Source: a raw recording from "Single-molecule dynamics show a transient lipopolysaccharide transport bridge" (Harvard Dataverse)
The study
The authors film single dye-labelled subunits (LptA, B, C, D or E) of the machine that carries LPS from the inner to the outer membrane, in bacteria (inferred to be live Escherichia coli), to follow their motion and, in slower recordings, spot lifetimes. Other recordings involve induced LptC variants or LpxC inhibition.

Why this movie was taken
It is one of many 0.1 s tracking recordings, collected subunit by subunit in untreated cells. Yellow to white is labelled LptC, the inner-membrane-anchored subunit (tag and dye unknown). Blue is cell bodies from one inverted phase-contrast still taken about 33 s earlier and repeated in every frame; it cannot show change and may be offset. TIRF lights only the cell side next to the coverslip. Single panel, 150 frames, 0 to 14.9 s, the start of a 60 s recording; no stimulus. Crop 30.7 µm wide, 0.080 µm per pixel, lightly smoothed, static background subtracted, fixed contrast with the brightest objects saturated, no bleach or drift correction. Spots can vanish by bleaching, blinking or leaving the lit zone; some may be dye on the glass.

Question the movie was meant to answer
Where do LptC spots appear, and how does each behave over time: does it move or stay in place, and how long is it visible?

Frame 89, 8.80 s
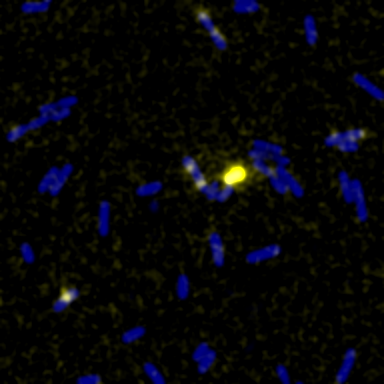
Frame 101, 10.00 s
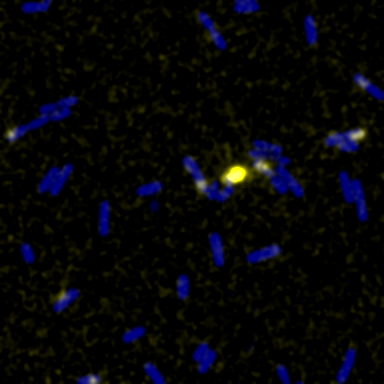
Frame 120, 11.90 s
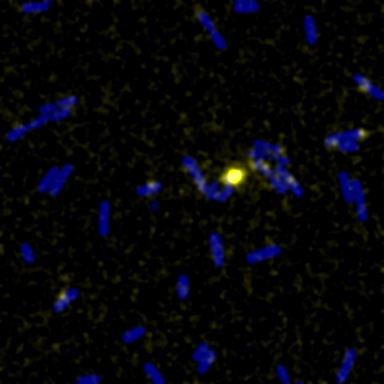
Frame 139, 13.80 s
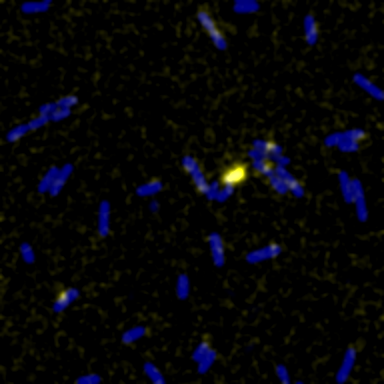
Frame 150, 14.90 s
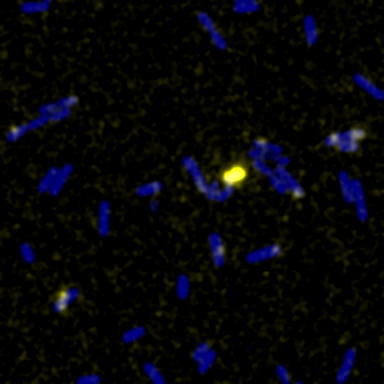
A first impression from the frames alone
One LptC spot is held for about 2 s, then moves off at an inner-membrane-like rate. Seen: a faint-to-moderate LptC spot stays within about 0.06 µm of a flank site to 13.5 s (clear at 11.9, 12.3, 12.7 and 13.1 s), shifts from 13.6 s, and is 1.2 µm away at the outer pole by 14.9 s. Tracked spread after the switch is roughly 0.1 µm²/s. Known: LptC has one transmembrane helix and should diffuse when it is not linked through LptA to LptDE. Inference: this could be release from a bridge without any stimulus, or from some other immobile partner. Bleaching cannot itself make a spot move, but a second molecule taking over could look the same. After 14.2 s it wanders only about 0.3 µm, either because the pole limits it or because it is held again.

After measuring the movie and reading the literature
One LptC spot pauses, then apparently moves off
In one untreated bacterium, a single labelled part of the machine that carries lipopolysaccharide outward stays still for about two seconds and is then followed 1.2 micrometres to the cell end, but a brief second light source at the moment of the switch means it may not be the same molecule throughout.

What could not be tested comes first. No docking-defective LptC, LptA depletion or labelled partner was available, so bridge release as the cause is untested. The two-emitter test could be run and went partly against the finding: at frame 137, exactly the switch, two emitters 0.53 µm apart fit better than one (dBIC 11.6), with the second near the later path. Brightness afterwards is 14-21% higher, though not doubled.

What is seen is one event in one cell. An LptC spot appears at frame 118 and stays for 19 frames within 0.05-0.06 µm, with no growth in mean squared displacement. It then shifts and is found about 1.2 µm away near the pole at frame 150. Kymographs and an unseeded tracker join it as one path. If it is one molecule, a pause-then-move model beats uniform diffusion by more than any of 120 simulations, with D 0.06 µm²/s (0.04-0.12) afterwards. The stage did not drift. Contrary to the reader's suggestion, it is still creeping at the end.

I put one molecule throughout at about 65%. The held spot itself begins to shift by about 0.2 µm in frames 137-138, and positions fill in gradually. A hand-off to a second molecule keeps about 35%. Spatial smoothing in the decoded frames could hide two close emitters; frames are not averaged in time.

Similar events occur elsewhere, but less securely than raw counts suggest. Brightness-matched releases are found in 14 of 63 paused LptC tracks in four movies, 5 of 59 for LptB and 0 of 16 for LptD. One-state simulations with each track's own mobility predict some by chance: releases exceed the simulated maximum in two LptC movies (039 and 6nm-021) and in LptB, but not in this movie or 040. LptD's zero is also what its low mobility predicts, so it is not a discriminating control. Two movies therefore support pause-and-release as a real LptC behaviour; no measurement here ties it to the bridge, which I put at about 40%.

The data belong to a paper titled "Single-molecule dynamics show a transient lipopolysaccharide transport bridge", which could not be opened. The general claim is in its title, and a later paper cites it for bridge lifetime in vivo. The nearest opened tracking study shows immobile-diffusive switching of PBP1b in E. coli. At most, the single-trajectory release is new, if the source does not plot it. This is a plausible example of an expected behaviour, not a discovery.

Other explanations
1. Hand-off: a held emitter bleaches or blinks as a second, mobile one appears. About 35%. For: two emitters favoured at frame 137 exactly, with light above a single spot and the second near the later track; +14 to 21% brightness afterwards; crowded cluster. Against: gradual positions and the early 0.2 µm shift; other frames such as 143 also have high total light (14,846 vs 13,963 at 137), so brightness alone is not specific.
2. Release from another immobile partner or the cell wall. About 24%. For: PBP1b in E. coli switches between immobile and diffusive states (PMC9997658). Against non-specific pausing: that paper's non-specific state lasts about 50 ms, here 1.9 s.
3. One-state diffusion by chance. About 1% for this track, but the population rule does give chance releases: about 5.5 expected against 19 seen without the brightness match, over four LptC movies.
4. Drift: not the stage. Cell movement cannot be checked against a single phase still, but is unlikely over 1.2 µm along the cell. Dye on glass: unlikely, as the spot moves within the outline.

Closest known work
Nearest opened: PMC9997658, ExTrack (passages): single PBP1b molecules in E. coli by TIRF switch between immobile (about 0.5 s and 50 ms) and diffusive states. Same behaviour; different protein and shorter holds. PMC12498426 (passages): cites the source paper for LPS stabilising the bridge and extending its lifetime in vivo; no tracking. Source PMC10842706 (not openable; title and record only): same data, claim of a transient bridge. PMC8727689 (opening of abstract only): Lpt complex stability on degradation of components. PMC12738788, PMC10208570 and PMC10794137 (searched by keyword) had no relevant passage. Left as possibly new: only the single-trajectory hold-then-release of LptC, if the source does not show it.

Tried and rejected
The first tracker jumped to neighbours and the saturated object; its printed track was discarded and refitted from hand-seeded positions with a neighbour model, so seeding could favour continuity, though the unseeded tracker agrees. My first reading gave hand-off 15%; the free two-emitter fit raised it to 35%. LptD 0/16 was first read as a clean negative; simulation of its own mobility also predicts 0, and Fisher p is 0.061 against LptC, so that claim is dropped. LptC vs LptB is p=0.046, uncorrected, with tracks pooled over movies. Time-reversed LptC tracks give 11 captures against 19 releases; not interpreted. Automated counts were not hand-curated, and crowded spots can be mixed (039 at (73,277)). LptE was not opened.
Processing: the decoded frames are enlarged 2x and spatially smoothed (noise autocorrelation 0.92 at 1 px, 0.5 at 3 px), which can blend two emitters closer than about 0.3-0.4 µm (inference) and reduces the real number of independent pixels. There is no frame averaging (temporal noise correlation -0.01), and static background subtraction cannot make a spot move (inference). Projection: D is a 2-D projection of a curved surface. Excerpt: the end at 14.9 s hides the fate of the spot.

